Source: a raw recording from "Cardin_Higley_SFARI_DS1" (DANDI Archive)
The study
MeCP2 regulates gene expression; its loss causes Rett syndrome and its excess MECP2 duplication syndrome. The collection was made to compare large-scale neocortical activity in awake, head-fixed control, MeCP2 knock-down and MeCP2 overexpression mice.

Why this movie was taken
It is one of many recordings, not chosen for its content. Female mouse 114, CRISPR MeCP2 knock-down; no stimulus listed. Widefield imaging (470 nm) of GCaMP, which brightens with pooled neural activity, shows both hemispheres of dorsal neocortex from above. Left: fluorescence at fixed contrast. Right: dF/F against each pixel's clip mean, black -3.3% to white +4.8%. 200 frames, 0.3 s apart (three raw frames averaged), 0 to 59.7 s. Wheel speed, in 2 s means, is mostly 15-36 cm/s, with 7 at 14-16 s, 0 at 24-26 s, 9 then 0 at 42-46 s and 8 at 52-54 s; face movement is also low at about 14, 24, 44 and 52 s. Limits: each pixel pools many cells; the image is subsampled, smoothed and interpolated. The authors corrected for blood flow, but midline and rear-vein changes are likely residual blood signal; mottling is noise. No motion or bleaching correction was added. Orientation and scale are unknown.

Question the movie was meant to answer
How does cortical fluorescence vary over space and time, and does it relate to running and face movement?

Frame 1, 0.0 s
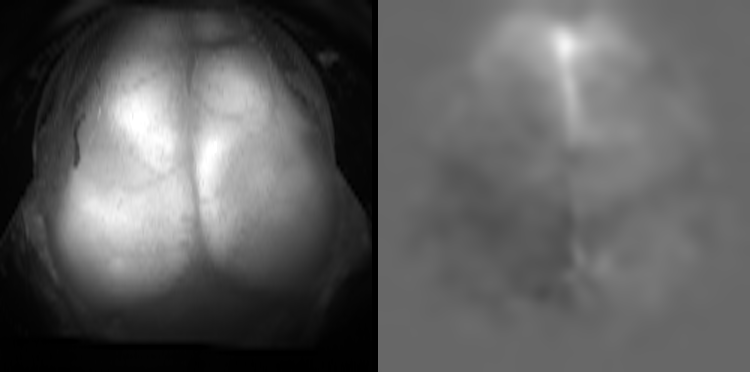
The two hemispheres of dorsal neocortex lie side by side in an awake mouse, divided by the midline and its large venous sinus. Neurons there carry GCaMP, which brightens as calcium enters active cells, so each pixel pools the spiking and synaptic activity of many cell bodies and processes. Cortical areas exchange signals through long-range and callosal axons, while thalamic input and neuromodulators such as acetylcholine and noradrenaline shift their shared state; in other mice, running and facial movement accompany widespread cortical activation. MeCP2 binds methylated DNA and tunes neuronal gene expression, so its knock-down could alter this coupling, though one animal without a control cannot show that.

The mouse is already running, according to the wheel record, yet most of its cortex sits close to its one-minute average. Activity is slightly below average in the broad, probably posterior, part of one hemisphere and near or slightly above it in the other, a weak asymmetry. The strongest signal follows the midline toward the narrower, probably frontal, end, and is likely residual blood signal from the sinus rather than neurons, although the faint bilateral haze beside it could include frontal activity. The uneven raw brightness probably reflects GCaMP expression, vessels and illumination, and does not by itself map activity.

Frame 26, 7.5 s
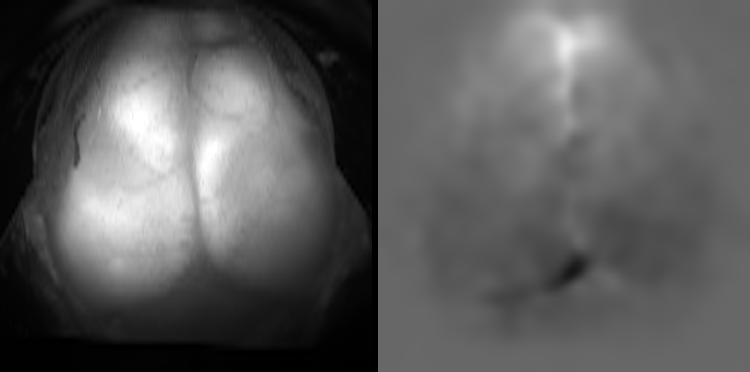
The mouse keeps running, and its cortex fluctuates around its average instead of holding one steady "running" level. The main dip comes at 3.0 s, when both hemispheres fall together to about 1% below average, most deeply in posterior, probably visual, cortex; by 3.6-3.9 s most areas are above average again. Posterior cortex is then low on one side at 4.8-5.1 s and slightly low on both by 7.5 s, while frontal cortex beside the midline sits above. The one-sided posterior deficit seen at the start therefore comes and goes, so it was probably a passing state rather than a fixed hemispheric difference. Shared thalamic or neuromodulatory drive, or callosal coupling, could lower and raise both sides together.

The largest swings belong to the midline sinus and the forked vessel region at its rear, which is dark at 1.2 s, very bright at 2.4 s, dark again by 3.0 s and keeps alternating until it is dark at 7.5 s. Its shape fits a venous sinus confluence, supporting a posterior identity for this end. Changing blood absorption, imperfectly corrected, explains this better than local neuronal firing; the cortical surface vessels hold their places, so sideways brain movement is unlikely to.

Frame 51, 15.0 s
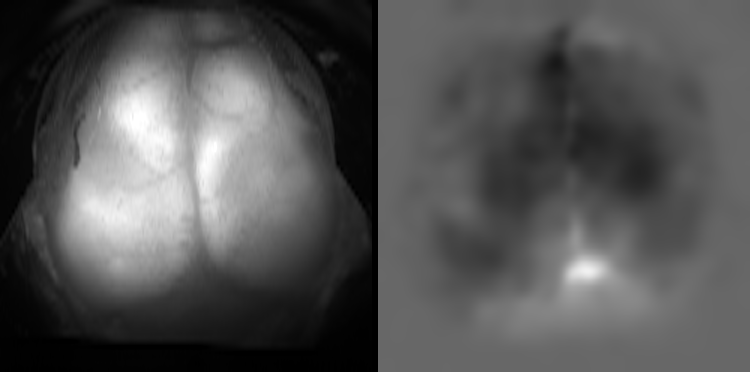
Cortical activity falls below average across both hemispheres as the mouse slows. By 13.8 s most of the dorsal cortex is dim, the average is lowest at 14.7 s, and by 15.0 s the drop is clearest in paired central patches flanking the midline, probably sensorimotor cortex, nearly 2% below average. The wheel record falls to about 7 cm/s at 14-16 s, and the face is also quieter. Reduced movement-related input and weaker cholinergic and noradrenergic drive, which track running and facial movement in other mice (PMC10238096), could together lower this pooled firing; the matching patches suggest shared subcortical input or callosal coupling. The 2 s wheel bins cannot show which changed first, and delayed blood absorption could deepen the dimming.

Slowing is not required for a dip, however. Paired posterior patches, probably visual cortex, were active at 8.7 s and below average by 9.9 s, more strongly in one hemisphere, while the mouse was still running. Both hemispheres then rose to about 1% above average twice, at 10.8-11.1 and 12.9 s. The rear sinus confluence turned very bright with each rise, yet it also brightens at 15.0 s while central cortex is dim, so the veins share some of the cortical swings without simply following them.

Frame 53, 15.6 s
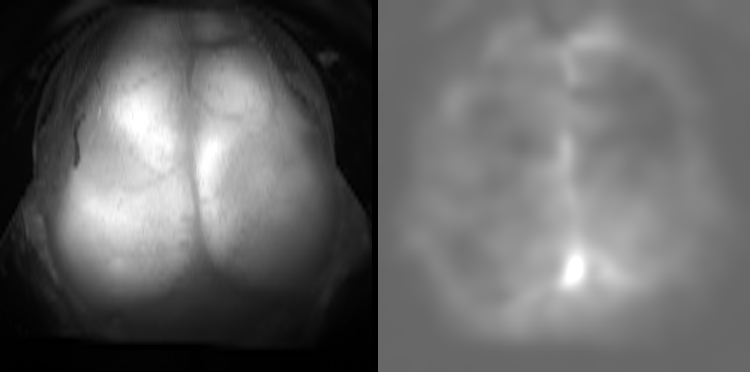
Cortical activity rebounds abruptly across both hemispheres. At 15.0-15.3 s lateral and posterior cortex is already recovering while the paired central, probably sensorimotor, patches stay nearly 2% below average; one frame later almost all cortex stands about 1% above average, and the central patches have caught up with their neighbours. Such a near-synchronous bilateral rise, with no visible travelling front, suggests a shared drive, such as thalamocortical input or an arousal-linked neuromodulatory surge, recruiting many areas together.

The rebound falls inside the slow 14-16 s wheel bin, just before faster running resumes, so it could reflect preparation for movement or its first strides; 2 s bins cannot tell these apart. A jump this fast fits GCaMP calcium better than a slow blood-volume change, but the midline and cortical rim also brighten, so imperfect blood correction may contribute. The rear sinus confluence was bright before the rise and stays bright through it, so it does not time the cortical change.

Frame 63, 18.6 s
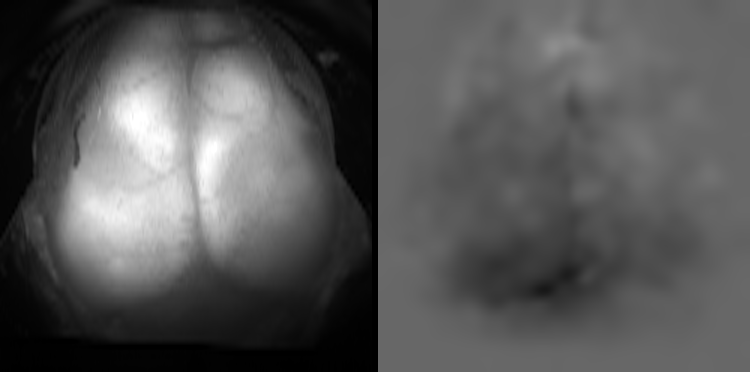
The cortex does not hold its rebound, even though the mouse is running again by the wheel record. Activity climbs one step further to a peak at 15.9 s, about 1.4% above average across both hemispheres and near 2% frontally, where the bright midline sinus may add to it. It then fades to slightly above average by 16.5 s and back to average by about 17 s. Between 18.0 and 18.6 s the posterior, probably visual, cortex falls below average in both hemispheres, more deeply and broadly in one, while frontal cortex near the midline stays near or slightly above average. The rebound therefore looks like a transient around the change in movement, probably a brief arousal or thalamocortical drive that fades. The later dip, like the one at 9.9 s, suggests that visual areas also fluctuate on their own during running.

The rear sinus confluence turns from bright to dark by 17.4 s, and its lateral branch darkens next. This precedes most of the adjacent cortical dip, so rising blood absorption may contribute there, although the dip's quick onset and spread beyond the vessels leave room for a real fall in neural activity.

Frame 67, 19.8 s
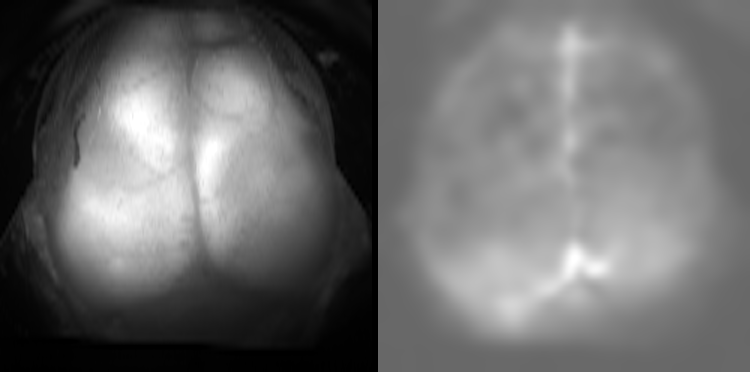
Cortical activity swings from below to above average across both hemispheres within about 0.6 s. The posterior dip persists to 19.2 s, involving both hemispheres; the cortex then passes slightly above average at 19.5 s and rises further by 19.8 s. The posterior, probably visual, areas that had dipped now rise most, to about 2.5%, while patches of frontal and central cortex gain less. This resembles the 15.6 s rebound, but no slow wheel bin accompanies it, so such bilateral surges do not require a large change in running speed. A shared thalamocortical or arousal-related drive could recruit both sides, perhaps with a change in visual input or a movement too brief for 2 s bins.

The midline sinus and rear confluence brighten in the same steps as the cortex. Reduced blood absorption may inflate the rise, especially near the rear veins, although its spread across cortex still allows a neuronal contribution.

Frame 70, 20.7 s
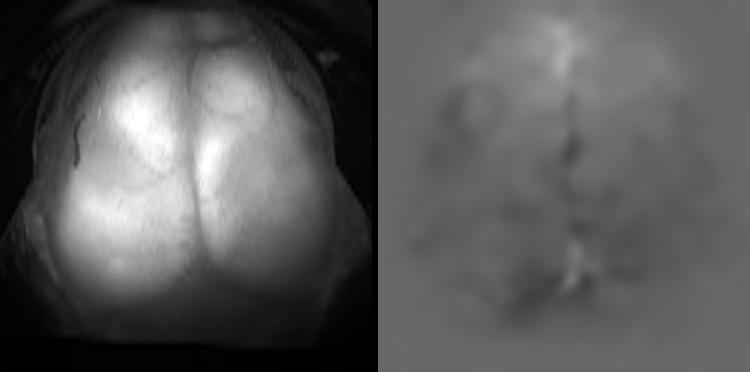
The bilateral surge ends within about a second, and the cortex falls back to its average while the mouse keeps running by the wheel record. At 20.1 s activity is still raised but more even, as frontal and central areas catch up with the posterior ones. By 20.4 s both hemispheres have dropped together to near average, and by 20.7 s posterior cortex sits slightly below it, while frontal cortex beside the midline stays slightly above. Loss of a shared thalamocortical or arousal-related drive could end activity on both sides at once, with frontal areas sustained separately.

However, most of the fall, from about 1.2% to 0.1% above average, occurs in one 0.3 s step, which would be fast for calcium to clear and the slower GCaMP variants to dim. The midline sinus darkens in the same step, so a quick change in blood absorption probably contributed to this surge and its end. The cortical surface vessels keep their positions, so sideways brain movement is an unlikely cause, although a slight tilt cannot be excluded.

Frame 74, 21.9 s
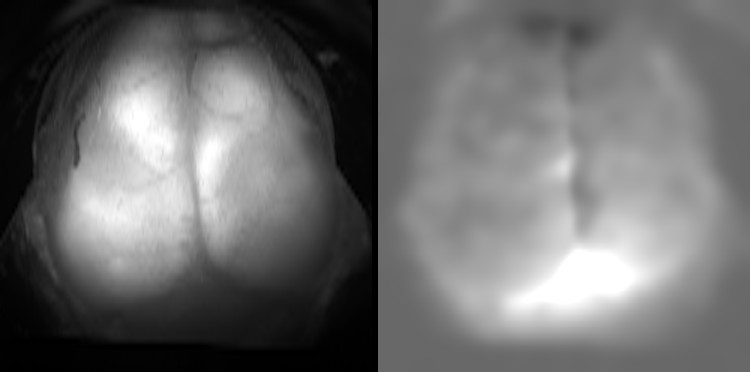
The rear of the brain produces the strongest signal change so far, but blood in the veins probably drives more of it than neurons do. Cortex stays slightly below average until 21.3 s, with the earlier frontal excess fading. By 21.6 s both hemispheres step above average as the rear sinus confluence lights up in its forked shape, and by 21.9 s the signal saturates across the confluence and spreads past the posterior cortical edge.

The frontal end of the midline darkens at the same time, the lateral rims brighten, and bright and dark strips flank the midline sinus. Firing alone would not explain this vein-centred, edge-bound, opposite-signed pattern. Less blood in the rear veins, and perhaps more at the front, would fit; in other mice, large midline draining veins lose blood volume rapidly when locomotion begins (PMC11931294). The surface vessels barely move, so a sideways shift of the brain is too small an explanation, but a tilt remains possible.

The milder bilateral rise inside the cortex, close to 2% centrally, may include shared arousal-related activity. It occurs while the wheel record still shows running, about two seconds before the bin with no running.

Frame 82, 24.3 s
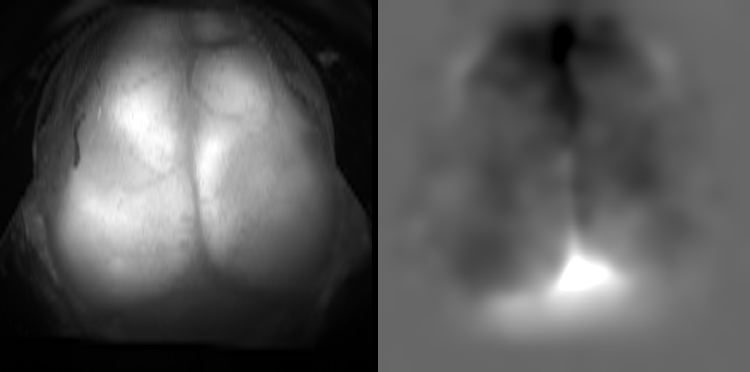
Cortical activity drops below average across both hemispheres as the mouse stops running. Until 23.4 s the cortex wavers: it stands near 1.6% above average at 22.2 s, frontal and lateral areas dip at 22.8 s, then cortex recovers, most strongly beside the midline and rear veins. By 24.0 s frontal cortex has fallen sharply, and by 24.3 s central patches on both sides and a posterior-lateral patch in one hemisphere are also dim. The wheel reads zero at 24-26 s and the face is quiet, so this second dip with reduced movement fits loss of movement-related input and arousal-linked neuromodulation, although 2 s bins cannot show which came first.

The deepest frontal loss surrounds the darkening sinus, so blood absorption probably exaggerates it; the patches away from the midline are better candidates for reduced firing. The bright rear confluence shrinks by 24.0-24.3 s but remains saturated, so the vein changes more slowly than the cortex and does not set its timing.

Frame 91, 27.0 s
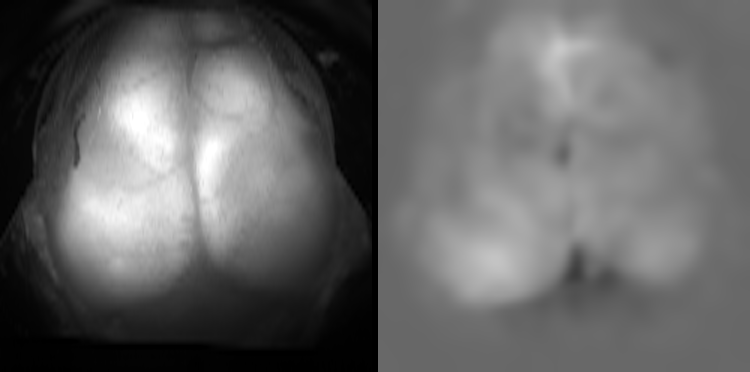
Cortex stays below average through the pause, then both hemispheres rebound together around the return of running. Frontal loss is deepest at 24.9 s around the dark sinus, while paired central, probably sensorimotor, patches reach their low of about 2.5% below average at 25.8-26.1 s. By 26.4 s most cortex is nearer average, with those patches still lagging, and by 27.0 s nearly all of it is above, most strongly in paired posterior, probably visual, areas. Central cortex also recovered late around 15.3 s, so this looks like a repeatable response to pausing and restarting. Arousal-linked neuromodulation and thalamocortical drive probably return together; in other mice, the onset of running depolarises primary visual cortex briefly and limb motor cortex more steadily (PMC5883328). The wheel's 2 s bins cannot show whether cortex or movement led.

The rear confluence turns from bright to dark by 25.5 s and stays dark through most of the rebound, so venous blood follows its own course there. It remains darker than the brightening posterior cortex at 27.0 s, favouring a neural contribution in cortex, whereas the frontal midline rise may be vascular.

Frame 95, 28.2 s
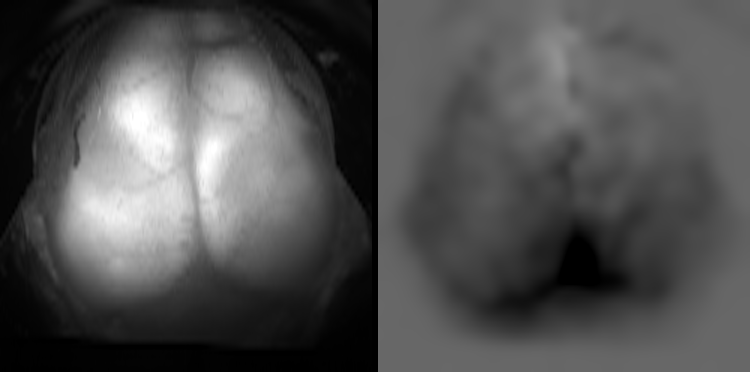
The cortex's rebound fades in about a second although the wheel record shows running, so the restart produces another transient rather than a sustained running level. The posterior, probably visual, patches weaken by 27.3 s and are near average at 27.6 s; by 28.2 s posterior and lateral cortex is below average on both sides, while frontal cortex beside the midline is at or slightly above it. A brief arousal-linked or thalamocortical drive may be subsiding, with GCaMP dimming as calcium clears; in other mice, primary visual cortex is depolarised only transiently when running begins (PMC5883328).

Blood probably adds to the later fall. The rear sinus confluence, which had been dark before the rebound and only partly lightened at its peak, is strongly dark again by 27.3 s; the darkness then spreads along its lateral branches and the posterior cortical edge by 27.9 s, and the surrounding cortex dims afterward. Veins filling with absorbing blood fit this order, perhaps partly fed by dilation after the neural surge. The decline before 27.6 s, away from these vessels, is the better neural evidence.

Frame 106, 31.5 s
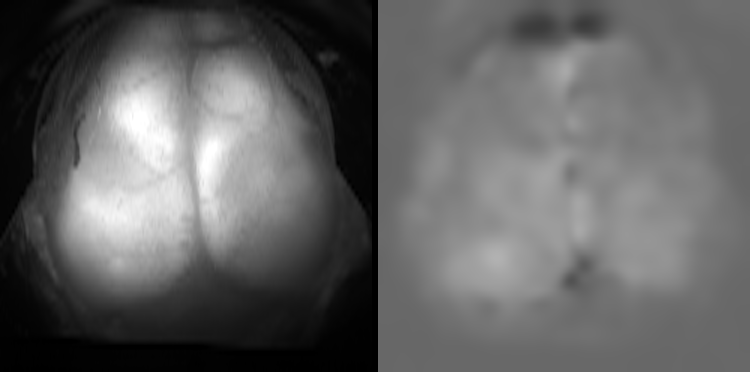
Both hemispheres go through another deep dip and rebound, now with a partial slowing: the wheel record falls from 27 to 13 cm/s at 30-32 s and the face is a little quieter. Cortex recovers to about average by 29.4-30.0 s, falls together at 30.3 s, and at 30.9 s averages about 2% below, lowest in frontal and central areas. By 31.5 s most of it is above average, with one posterior, probably visual, patch strongest. A shared thalamocortical or arousal-related drive may lapse and return with a hesitation, much as around the fuller pauses, although the dip and the rebound both fit inside one 2 s bin and cannot be ordered against movement.

Blood probably exaggerates this dip: darkness builds along the frontal midline sinus, saturates around it, and largely clears within one 0.3 s step. Paired dark patches remaining at the frontal edge also suggest vessels. The rear confluence is moderately dark throughout and does not pace the fall. The posterior rise, away from these vessels, is the better neural candidate.

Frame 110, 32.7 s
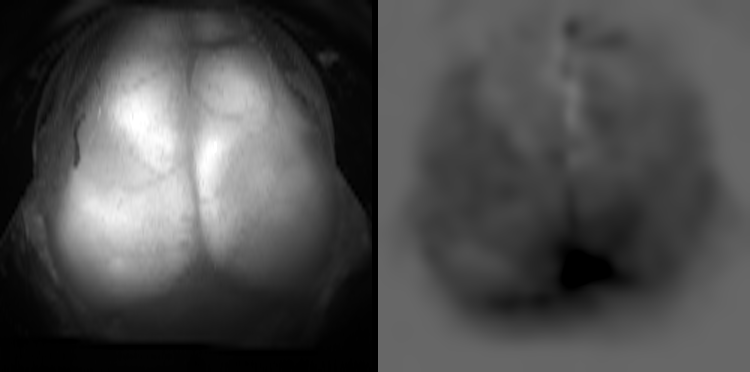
The cortex's rebound becomes even and bilateral, then collapses within a second as the wheel record picks up again after its slower bin. At 31.8 s both hemispheres average about 1.7% above, and the posterior, probably visual, area that had lagged now matches its partner, so shared thalamocortical or arousal-related drive probably reached both sides. By 32.1 s activity has halved almost everywhere, with frontal cortex slightly ahead; this early, widespread decline away from the veins is the best sign of reduced firing, although the rear confluence turns from neutral to dark in the same step.

Blood probably dominates what follows. The dark signal extends from the confluence into the midline sinus and lateral branches by 32.4 s, and by 32.7 s the posterior edge, lateral rims and most cortex are below average, while the frontal midline is near average. As at 27.3-28.2 s, the veins and posterior edge darken before most cortex drops below average, which fits venous filling. It begins very soon after the peak for activity-driven dilation of large veins, so a movement-related rise in venous pressure may contribute.

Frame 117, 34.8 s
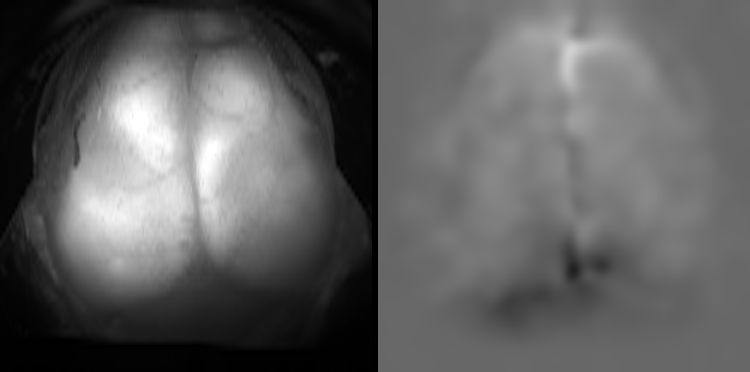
Both hemispheres sink into the broadest dip so far, then rebound above average within about 1.5 s, although the wheel record still shows running at 24 cm/s and the face is not quiet. The fall deepens until 33.3 s, when cortex averages about 2% below, lateral areas included, and darkness saturates at the rear confluence, posterior edge and frontal midline sinus. A lapse in shared thalamocortical or arousal-related drive may contribute, but vessels and edges change most, so blood absorption probably dominates. Much of the darkness clears in one 0.3 s step by 33.6 s, which favours a brief venous pressure pulse over slow filling; surface vessels hold their places, so sideways displacement is unlikely.

Cortex sags again slightly at 34.2 s, then rises on both sides through 34.5-34.8 s. This rise is broad, without the posterior lead of some earlier rebounds. A frontal vessel branch, dark at 33.0 s, is now bright, so the frontal rise is probably vascular; the milder gain in central cortex, while the rear confluence stays dark, is the better candidate for returning neural activity.

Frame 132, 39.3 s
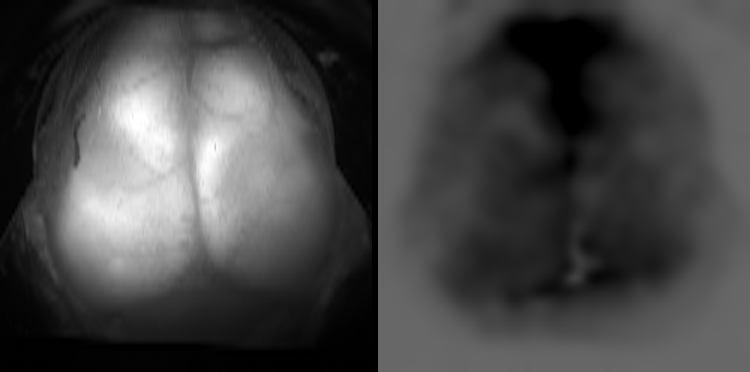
The cortex makes two modest activity swings and then falls into one of the deepest dips so far. At 35.1 s a broad rise peaks with posterior cortex raised on both sides; by 35.4 s most of it has faded, but one posterior, probably visual, patch stays raised while its partner is back to average. This focal remnant, away from the main veins, is the best neural candidate here and may reflect local visual drive. Both hemispheres slip slightly below average by 36.3-36.6 s, then rise together by 37.8-38.1 s across central and posterior cortex.

Between those times the rear confluence flips from saturated dark to saturated bright as frontal cortex dims, again suggesting a shift of venous blood.

Between 38.4 and 39.3 s nearly all cortex drops, as the wheel record eases from 24 to 17 cm/s and the face grows quieter. The veins lead: the rear confluence is saturated dark at 38.7 s while cortex is still near average, and the frontal midline sinus follows at 39.0 s, before the deepest cortical step. Blood absorption probably dominates there, while lapsing arousal-linked or thalamocortical drive could contribute to the broad bilateral loss. A thin bright fork remains inside the dark rear at 39.3 s.

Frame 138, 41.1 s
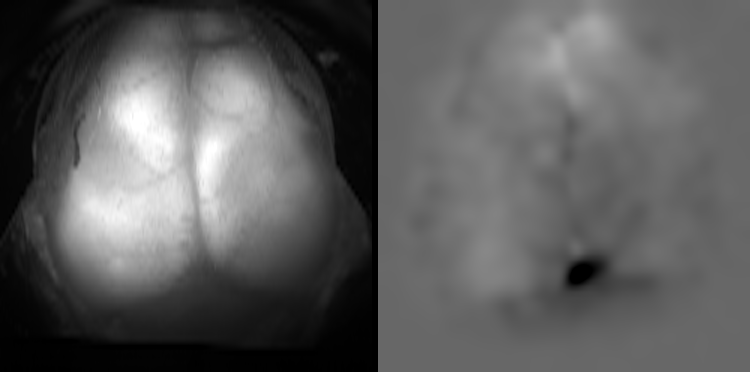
Both hemispheres sink to the bottom of this dip, the lowest of the clip so far, recover gradually, then rise slightly above average in one step. At 39.6-39.9 s the loss is deepest, about 3% below average, in paired central, probably sensorimotor, patches set apart from the frontal midline sinus. They still lag at 40.5-40.8 s, after lateral cortex has nearly recovered. Their symmetry and distance from the main veins make reduced firing plausible, through a lapse in shared thalamocortical or arousal-linked drive. The same patches were low at 15.0 and 25.8 s around pauses; here the mouse is still running, but only at 15-17 cm/s and with a quieter face than in most running bins. The pattern therefore does not need a full stop, and reduced or briefly halted movement could still underlie it.

The last step, at 41.1 s, is less clearly neural: the frontal sinus flips from strongly dark to bright within 0.3 s, as expected from a venous pressure change. The rear confluence had already turned dark by 40.2 s, during the gradual cortical recovery, so it again follows its own vascular course.

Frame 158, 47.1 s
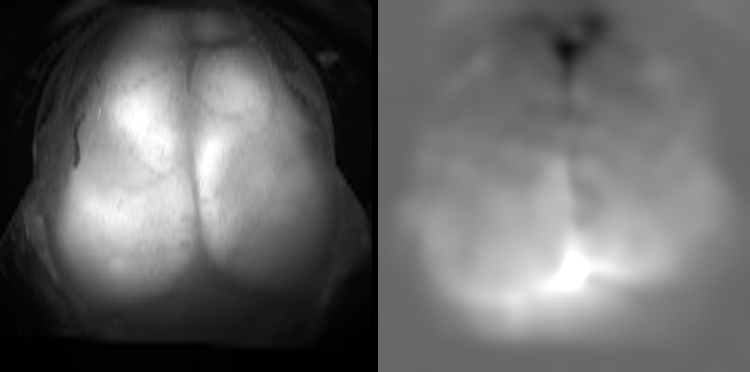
Activity falls across both hemispheres as the mouse slows, stays low through the pause, and rebounds around the return of running. Cortex is still near average at 42.0 s but broadly dim by 43.2 s. The loss then settles into frontal cortex and the paired central, probably sensorimotor, patches from 44.1 to 46.8 s, while posterior-lateral cortex recovers first. With the dips at 15.0, 25.8 and 30.9 s, this one strengthens the link to reduced movement-related input and arousal-linked neuromodulation; the face is quiet too. The patches persist while the rear confluence goes from dark to mixed to bright, so that vessel does not explain them; the dark frontal sinus beside them might deepen them.

At 47.1 s the central patches step about 1% above average and posterior cortex is brightest, with frontal cortex last. Returning thalamocortical drive may contribute, but the saturated rear confluence, glow past the cortical edge and dark frontal midline resemble 21.9 s. Emptying of the rear veins probably inflates this rise, since large midline veins lose blood volume early in locomotion in other mice (PMC11931294).

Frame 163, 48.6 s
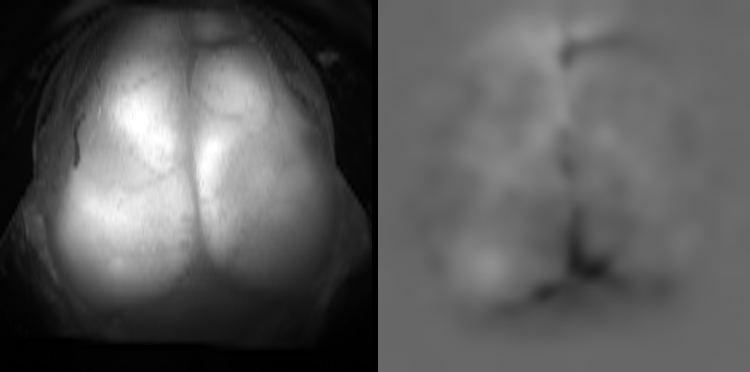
The restarting mouse shows the largest surge of the clip, and then its cortex returns to about average within a second while running continues by the wheel record. At 47.4 s the signal saturates across the rear confluence and much posterior cortex of both hemispheres, with gains of about 3% in central cortex, 2% laterally and a dark frontal midline. By 47.7 s the peak has shifted into one posterior hemisphere. Returning thalamocortical or arousal-linked drive probably contributes, but the spread past the cortical edge suggests that venous emptying inflates the surge. In other mice, even a calcium-insensitive GFP brightens by about 1% in visual cortex at locomotion onset (PMC12119086), so blood alone could supply part of it.

One posterior, probably visual, patch stands out longest: it fades from 48.0 to 48.6 s in step with the rest of cortex, but from a higher peak, while the confluence beside it flips from saturated bright to dark. That independence from the veins, and a decline slow enough for GCaMP, favour local firing, as with the one-sided patch at 35.4 s. The patch overlies a small spot of bright raw fluorescence, but the surface vessels move too little for displacement to produce it.

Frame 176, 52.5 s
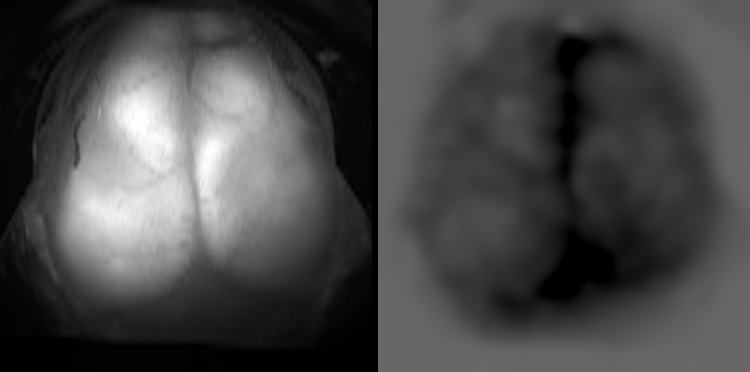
Cortical activity dips and gradually recovers during the fastest running of the clip, 34-36 cm/s, then both hemispheres dim sharply as the wheel record slows. The first dip, at 49.2 s, is broad and nearly even. Cortex is close to average by 49.8 s and rises to about 1% above by 51.3 s, slightly more in central and frontal than in posterior-lateral areas. Because this climb takes over a second while the rear confluence stays dark, returning thalamocortical or arousal-linked drive is plausible, although the bright frontal midline is probably vascular.

The second fall begins in the veins: the midline sinus and rear confluence darken by 51.9 s while much cortex is still slightly raised. By 52.5 s the sinus is saturated along its length and the cortical rims are darker than much of the interior. Blood absorption probably dominates. The wheel reads 8 cm/s at 52-54 s and the face is quiet, so reduced arousal-linked drive may contribute, but the paired central patches of earlier slowing dips do not yet stand out.

